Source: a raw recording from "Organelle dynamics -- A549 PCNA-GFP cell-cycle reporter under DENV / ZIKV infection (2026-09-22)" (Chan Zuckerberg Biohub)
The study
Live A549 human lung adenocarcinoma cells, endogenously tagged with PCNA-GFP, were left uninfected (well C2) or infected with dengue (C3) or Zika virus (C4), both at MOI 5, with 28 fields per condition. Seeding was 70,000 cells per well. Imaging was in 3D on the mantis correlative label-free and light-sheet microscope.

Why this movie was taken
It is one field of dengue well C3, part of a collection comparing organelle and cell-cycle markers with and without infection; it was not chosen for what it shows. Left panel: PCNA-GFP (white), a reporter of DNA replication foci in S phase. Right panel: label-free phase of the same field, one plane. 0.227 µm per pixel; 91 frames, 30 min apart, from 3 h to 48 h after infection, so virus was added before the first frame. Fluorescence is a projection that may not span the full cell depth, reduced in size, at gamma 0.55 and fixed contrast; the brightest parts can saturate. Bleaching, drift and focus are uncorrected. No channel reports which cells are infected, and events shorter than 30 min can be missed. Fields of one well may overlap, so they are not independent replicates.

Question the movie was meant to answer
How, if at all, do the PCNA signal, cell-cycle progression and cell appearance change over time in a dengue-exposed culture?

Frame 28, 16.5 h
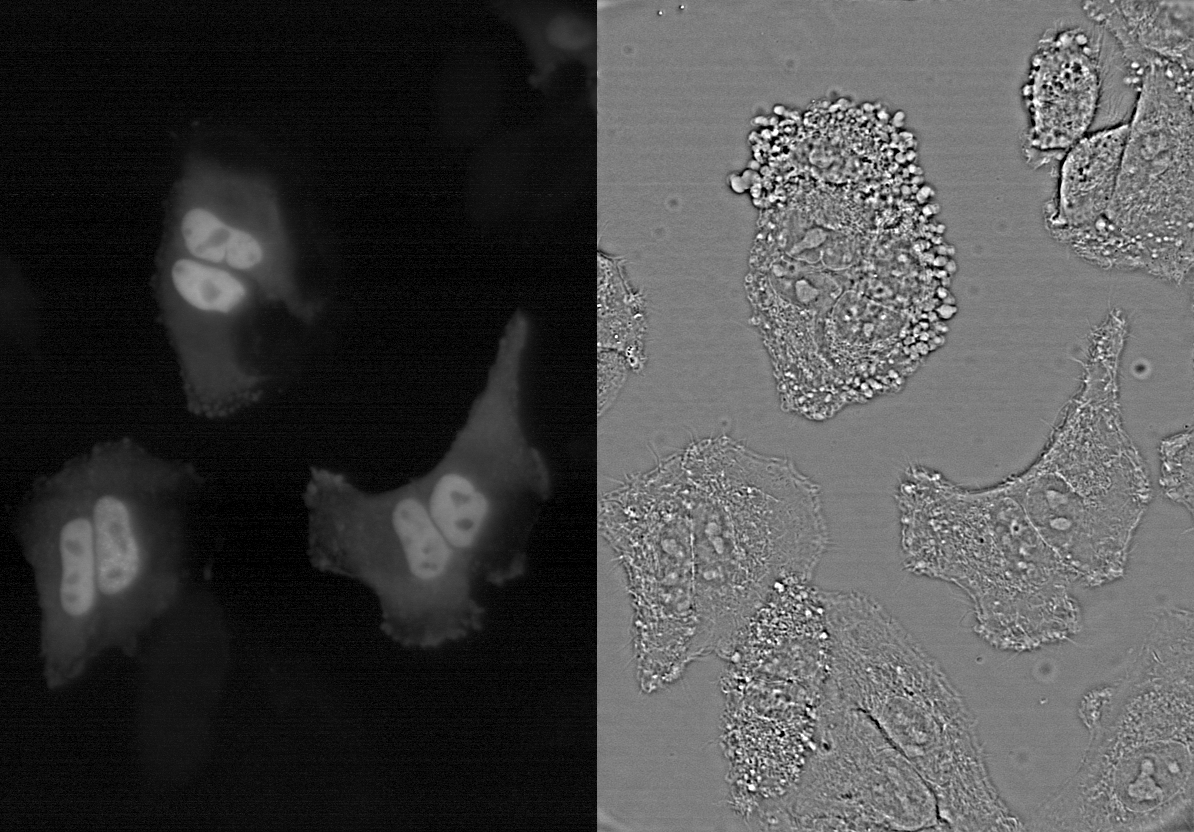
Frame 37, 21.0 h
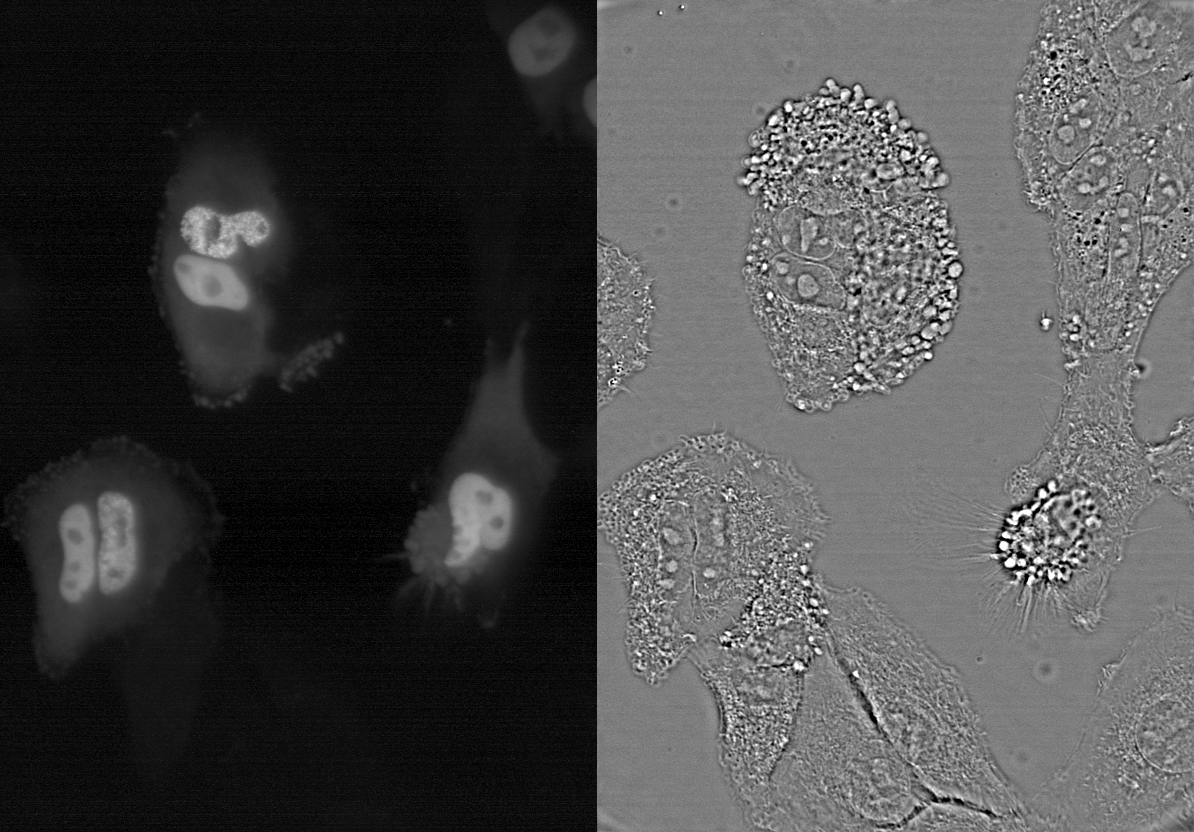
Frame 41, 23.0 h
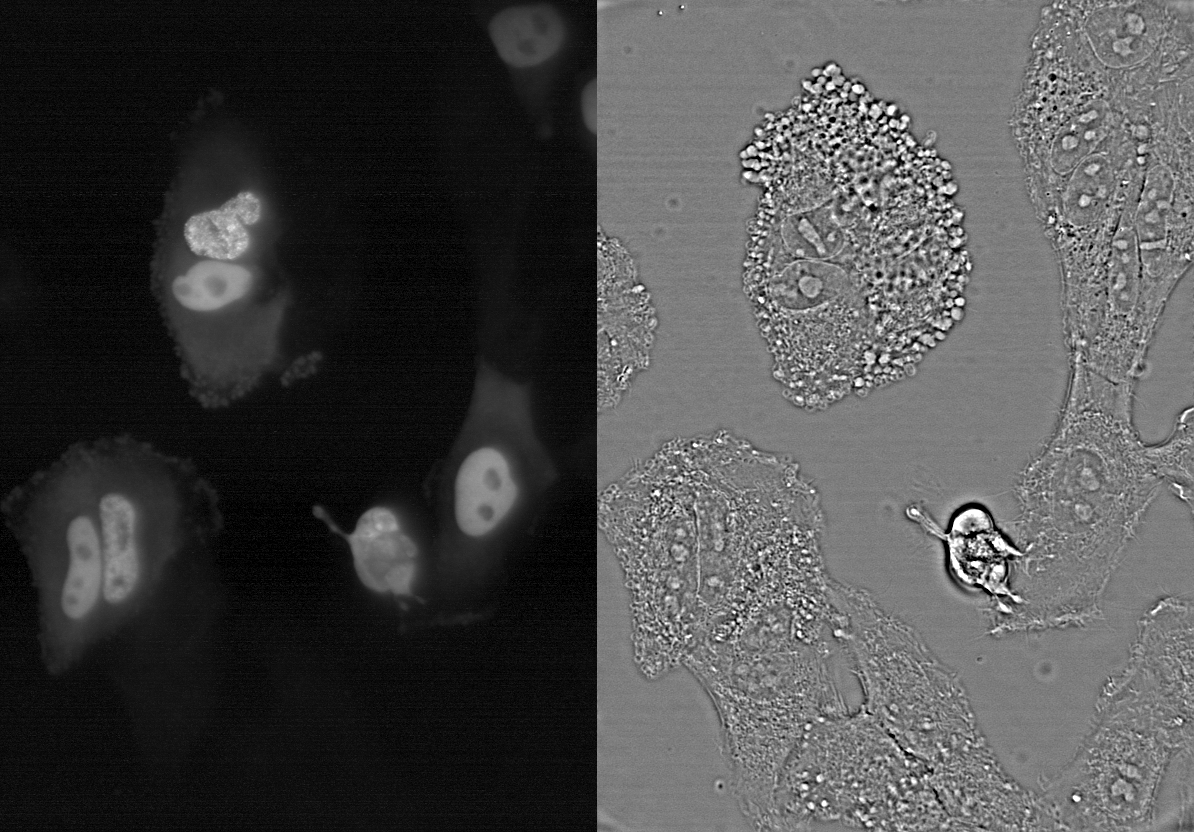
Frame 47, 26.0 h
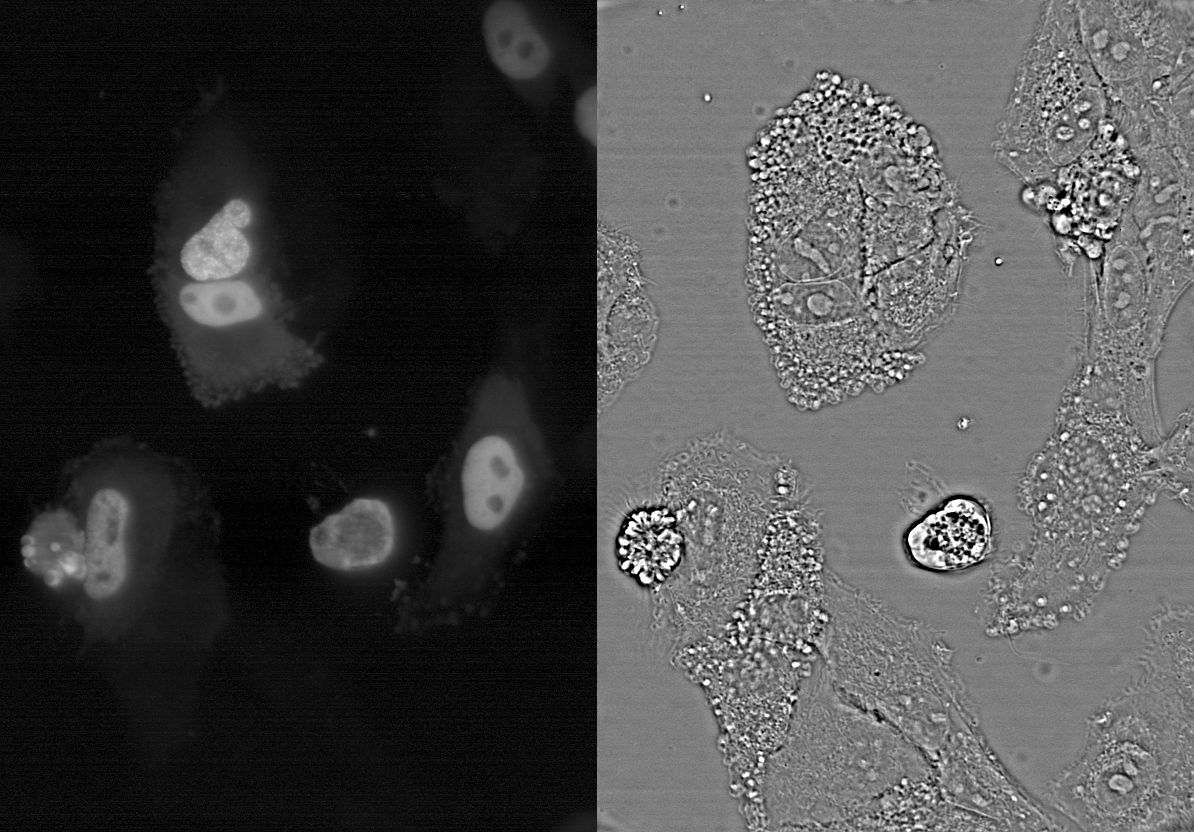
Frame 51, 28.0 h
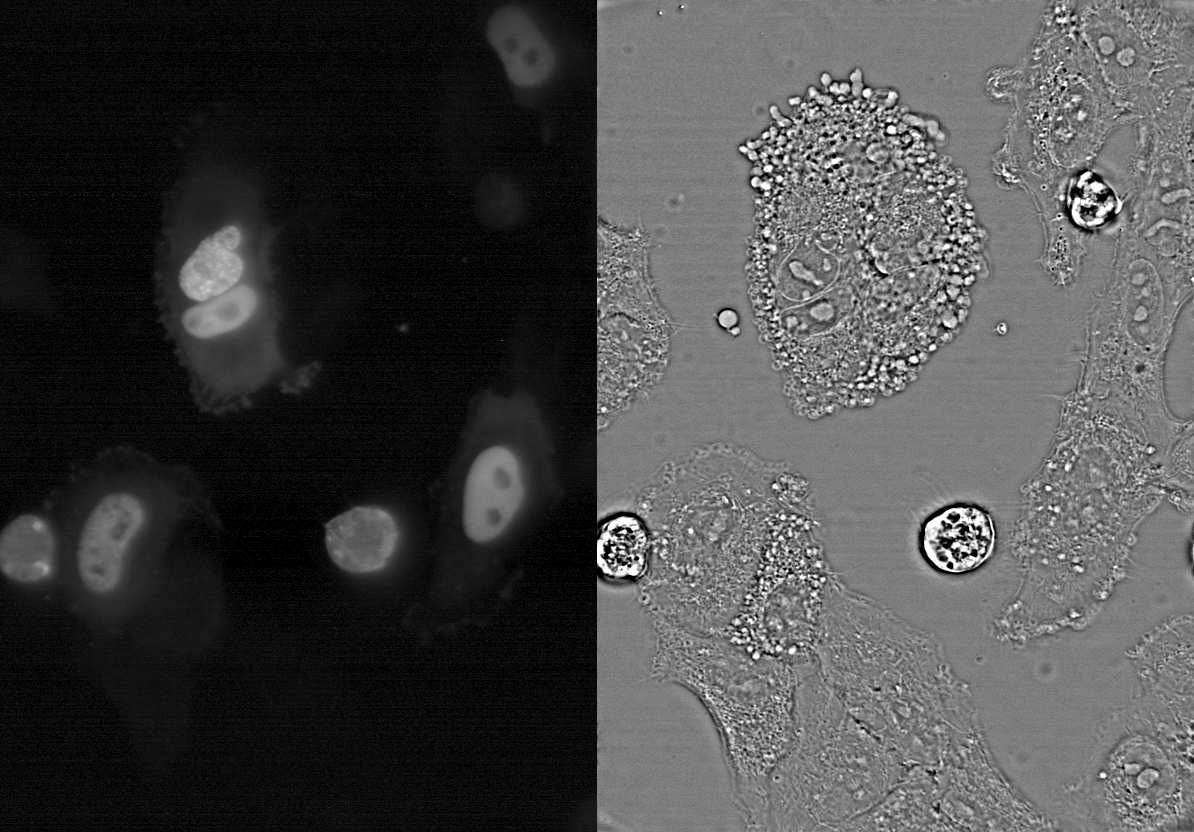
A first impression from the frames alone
Sisters split between replicating and never replicating in both informative pairs. Seen: in the left pair one nucleus gains foci at 16.5-17 h and the other has none up to its death at 25-26 h. In the upper pair one gains foci at 18.5 h and the other stays smooth until 38 h. Known: sisters usually have correlated cycle timing, and inherited damage with p21 can hold daughters in G1. Inference: unequal inheritance of virus, damage or cell-cycle regulators could set the split. The right pair, with no S phase in either daughter, shows that entry failure can also be shared.

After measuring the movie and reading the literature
Sister cells split: one copies DNA, one doesn't
In two of three pairs of newly divided sister cells in a dengue-exposed field one sister visibly started copying its DNA and the other did not, but one of eight uninfected pairs did the same, and too few pairs were counted to tell whether the virus matters.

What cannot be tested comes first: no channel shows infection, p21, damage or CDK2 activity, so the cause of the split is untested. The one test available, split rate in dengue against mock, is too small to decide: 3 of 6 dengue pairs against 1 of 8 mock (hand-calculated Fisher p about 0.25).

After division each daughter decides whether to copy its DNA; PCNA gathers into bright foci when it does. In this field three tagged mothers divide about 7-10.5 h after infection. In two of the three pairs one daughter gains clear foci, at 17 and 18.5 h, and the other does not. This is seen and measured. Sisters lie side by side in one image, so focus, bleaching or display scaling cannot easily produce the difference. The projection may miss some depth and 30 min sampling may miss brief events, but a whole S phase, hours long, should not be missed in the smooth sisters.

'Never replicating' holds less well. The left smooth sister lived 16 h after division, within the 5.5-24 h that mock entrants took. The upper one had 30.5 h, beyond every mock entrant, yet one mock daughter also had no foci for 27 h while its sister entered at 12 h. In the right pair one daughter degenerated early.

So a complete split does not need virus. It is also published: asynchronous decisions in daughter pairs (PMC8703172), and one-arrested, one-cycling pairs in 14% of unperturbed divisions followed by PCNA (PMC5364389). Those rates are lower than the 3 of 6 here, and mock sisters are more alike than chance (p = 0.045), so a virus contribution is not excluded. A shared block at 18-20 h, applied to mock timings, mostly predicts both sisters entering in the main pairs.

S entry itself looks lower: 3 of 11 daughters in six dengue pairs against 12 of 12 in six mock pairs. These cells were hand-picked from one well each, sisters are not independent, and later cases weaken the contrast: one mock non-entrant and two dengue entrants. Foci in the two main-movie entrants faded after 8-10 h without a late stage, but another dengue nucleus kept foci at least 14 frames, the index misses faint foci, and earlier-starting dengue-exposed cells finished S and divided. A related flavivirus raises the G1 fraction in A549 (PMC5966567).

Verdict: the split is real in these two pairs, known in kind, and its cause cannot be told from this movie.

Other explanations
Not mutually exclusive with the leading account.
(a) Unequal inheritance of p21 or DNA damage, virus not needed (about 35% as mechanism). For: PMC5364389 reports single-sister arrest in unperturbed cells and proposes this. Against: nothing measured here.
(b) Unequal virus load or effect between sisters (about 20%). For: 3 of 6 dengue pairs split, against 1 of 8 mock. Against: a mock pair splits; the count difference is not significant; no infection readout; sisters of both kinds die (A, B, L, 0216 U).
(c) Artefact: missed foci, focus, depth or wrong sister (under 5% for the two main pairs). For: a projection that may miss depth, 30 min sampling. Against: sisters lie side by side in the same image, one with foci and one at baseline, over many frames.
(d) Pure censoring of a slow cell (about 60% for L, 15% for B and 0216 D). For: L had 16 h. Against: B 30.5 h and 0216 D 38 h exceed every mock entrant's lag (maximum 24 h).

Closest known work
PMC8703172 (opened at passages), the nearest: asynchronous proliferation-quiescence decisions within daughter pairs in 3T3 and prostate cancer cells. Same: the split itself. Differs: G0 reporter, no virus.
PMC5364389 (opened at passages): PCNA imaging of unperturbed RPE1 cells; of 64 divisions 70% both cycle, 16% both arrest, 14% one of each; sister G1 length R = 0.53. Same: split read with PCNA. Differs: no virus, other cell type, p21 measured.
PMC11876327 (opened at passages): A549 with mRuby-PCNA and a CDK2 reporter, p21-dependent quiescence. No sister-split result in the passages I read.
PMC5966567 (opened at passages): Japanese encephalitis virus, MOI 5, raises the G1 fraction in A549 at 24 h. Different virus, fixed populations, no lineage.
PMC5464964 (abstract only): endogenous PCNA as a cell-cycle and quiescence reporter.
Left as new: only that such splits are seen in a dengue-exposed A549 culture; no virus-specific part is shown.

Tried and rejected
The first automatic segmentation over-split nuclei and was replaced by keyframe-seeded tracking.
The shared cut-off model fits the main pairs poorly.
Results against a dengue-specific reading: mock non-entrant at 27 h; two dengue nuclei in field_C_3_0106 that enter at frames 33 and 40 and may be sisters, which would be a pair with both entering, but a second division at the field edge leaves this unresolved; the second of these still has foci at frame 54, against a general S-phase stall; dengue-exposed mothers, and a field_C_3_0216 cell replicating from about frame 7 past frame 31, complete S and divide, so not every cell is blocked. The visible daughter of that last cell shows no foci for about 22 h, within the mock range.
Method limits: in 0216 U the index falls below threshold at frame 39 though faint foci remain by eye to frame 53, so the index understates how long weak foci last, and the 8-10 h durations in A and R may be short. The second member of a mock pair in field_C_2_0030 (frame 33) was not followed surely past frame 61 and was not scored.
Not tested: Zika, infection status, DNA content, the other fields of each well.

